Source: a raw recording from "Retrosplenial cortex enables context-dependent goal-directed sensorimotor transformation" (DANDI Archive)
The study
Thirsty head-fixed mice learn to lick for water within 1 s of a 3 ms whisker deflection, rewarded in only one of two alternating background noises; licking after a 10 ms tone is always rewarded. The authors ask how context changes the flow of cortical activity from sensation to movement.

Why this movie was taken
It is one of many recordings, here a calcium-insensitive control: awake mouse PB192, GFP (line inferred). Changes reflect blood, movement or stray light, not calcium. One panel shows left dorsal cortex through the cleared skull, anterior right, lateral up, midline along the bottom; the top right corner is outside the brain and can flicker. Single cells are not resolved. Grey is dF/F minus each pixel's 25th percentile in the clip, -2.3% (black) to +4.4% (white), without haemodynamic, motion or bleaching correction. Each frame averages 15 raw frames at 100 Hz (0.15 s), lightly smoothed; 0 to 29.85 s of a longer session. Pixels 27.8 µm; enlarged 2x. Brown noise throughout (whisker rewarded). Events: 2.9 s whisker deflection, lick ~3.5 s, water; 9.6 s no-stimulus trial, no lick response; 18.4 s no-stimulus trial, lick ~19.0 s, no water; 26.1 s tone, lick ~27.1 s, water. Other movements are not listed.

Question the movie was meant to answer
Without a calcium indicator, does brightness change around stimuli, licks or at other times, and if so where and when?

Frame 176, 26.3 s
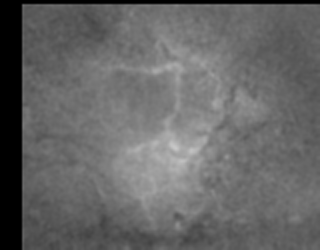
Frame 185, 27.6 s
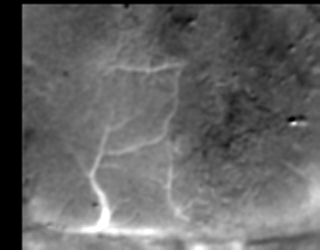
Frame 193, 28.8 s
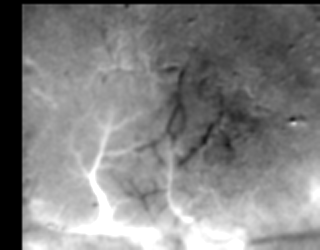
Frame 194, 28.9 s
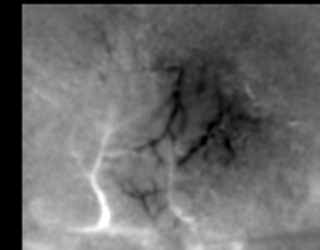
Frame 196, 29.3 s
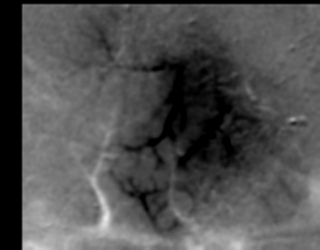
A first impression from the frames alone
The same central vessels change from brighter than their surroundings to almost black within about 3 s, and this happens in large discrete events. Frames: the loop, oblique artery and lateral vessel are bright at 25.5 s (the Y-shaped branch is clearest at 24.6 s). Nearly the same paths are dark at 28.8-29.3 s, and the network is also dark at 0.3-0.8 and 5.8-6.3 s. Knowledge: haemoglobin absorbs GFP excitation and emission light, so dark fits more blood in an arteriole. Inference: the arterioles move between a narrowed and a dilated state. The events look stereotyped rather than graded. The lateral half of the network could carry a vessel-shaped, several-percent signal through whisker cortex that a calcium analysis would have to remove.

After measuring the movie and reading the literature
Brain surface vessels darken after most licking bouts
After 8 of 9 recorded licking responses in four mice, a branching set of brain-surface vessels, probably arteries filling with blood, became darker than its surroundings within about one to two and a half seconds, by varying amounts rather than by switching between two states.

What could not be tested comes first: no vessel diameter, reflectance or raw structural image is available, so artery identity and dilation are inferred. The claim of two discrete states was testable in part and is not supported.

What is seen is a real reversal. Without a calcium sensor, a branching vessel network goes from slightly brighter than its flanks to clearly darker in about 3 s: oblique +0.71 to -1.07%, Y +0.19 to -0.97%; the lateral vessel turns dark only at about 29 s. Noise is about 0.05% and displaced masks never reach the trough. The mask from this event also finds the two earlier events and two events in the same mouse's other session.

'The same vessels' holds strictly for 2 of 5 segments. In the central loop and left branch, the bright line at 27-28 s lies 2-4 display pixels beside the later dark one, probably a neighbouring vein. The bright phase is also inflated by the percentile reference.

Across six movies the network darkened after 8 of 9 testable licks and 0 of 10 no-lick trials, in three GFP mice and one GCaMP mouse. Five hits define their own mask; without them it is 3 of 4. The miss is the unrewarded lick at 19.0 s, yet PB193 darkened after both unrewarded licks. At least six shallower or clip-edge troughs have no listed lick before them, so licking is neither sufficient nor necessary; unlisted movement is the obvious candidate, untested.

Trough depths form a continuum, and unclipped frames prefer one Gaussian in 2 of 2 clips; all frames of the main clip lean slightly the other way. Clipping removes the deepest frames, so bimodality stays open but unsupported. Nor is the order of recruitment stereotyped: oblique leads in 2 of 4 large events.

The best reading is graded dilation of pial arteries with movement. Profiles are mainly single troughs, not displacement doublets, and in the main clip a medial vein stays brighter than its flanks while arteries darken; in one event of the other session that vein is nearly neutral. Averaging and smoothing could merge neighbouring vessels but not create this change.

The source paper uses GFP only to show that sensory-evoked patterns are absent; passages read have no vascular analysis. The nearest opened paper, PMC11931294, already reports draining veins losing blood first and arteries then filling in proportion to running; PMC12119086 shows haemodynamic GFP signals. What remains is a vessel-resolved licking example, useful as a warning for late GCaMP signals.

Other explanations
1. Displacement or focus alone, about 7%: predicts bright/dark doublets; profiles are mainly monopolar, but motion texture is visible and lateral/central positions wander by 1-4 px, so it contributes.
2. Neighbouring vein bright, then artery dark, as the whole effect, about 5%: fits central and left branch at 27-28 s, not oblique or Y.
3. Oxygenation without volume, about 3%: near-isosbestic light makes it weak (knowledge).
4. Two-state (bistable) arterioles, about 5%: troughs form a continuum, unclipped frames favour one component; all-frame fit in one clip goes slightly the other way.
5. Display reference: exaggerates the bright phase, cannot create the dark one.

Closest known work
Nearest, opened: PMC11931294. At locomotion, total haemoglobin falls early in draining veins, then rises in whisker-cortex arteries, scaled with running. Same vein-then-artery order and graded size; differs in running instead of licking, and reflectance instead of GFP.
PMC12119086 (opened): GFP changes in widefield and two-photon imaging from haemodynamic occlusion, correlated with vessel area; locomotion and gratings, widefield as region averages.
PMC7556878 (opened): locomotion dilates pial arterioles in head-fixed mice; blood volume attenuates GFP in photometry.
PMC8802326 and PMC7481125 (abstracts only): fidgeting drives haemodynamics; retrograde pial dilation.
Left as new: only a vessel-resolved GFP example during licking, with 8 of 9 licks against 0 of 10 no-lick trials.

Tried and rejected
Two-state contrast: unsupported, not excluded because of clipping. Motion alone: rejected as main cause. Displaced-mask null: exceeded. Circular mask: checked by swapping masks between events and sessions. Reward needed: rejected by PB193, 2 of 2 unrewarded licks. Fixed anterior-first order: not supported.
Processing: 15-frame averaging (0.15 s) and 0.8 px smoothing cannot make a 3 s vessel-shaped change, though they blur lines and could merge adjacent vessels; the percentile reference inflates 'bright'; clipping flattens deep events; six 30 s excerpts, all starting 2.9 s before a trial, are not a random sample. Diffuse tissue dips in the calcium movies were not counted. Searches for licking-linked artery darkening in GFP gave no direct hit.

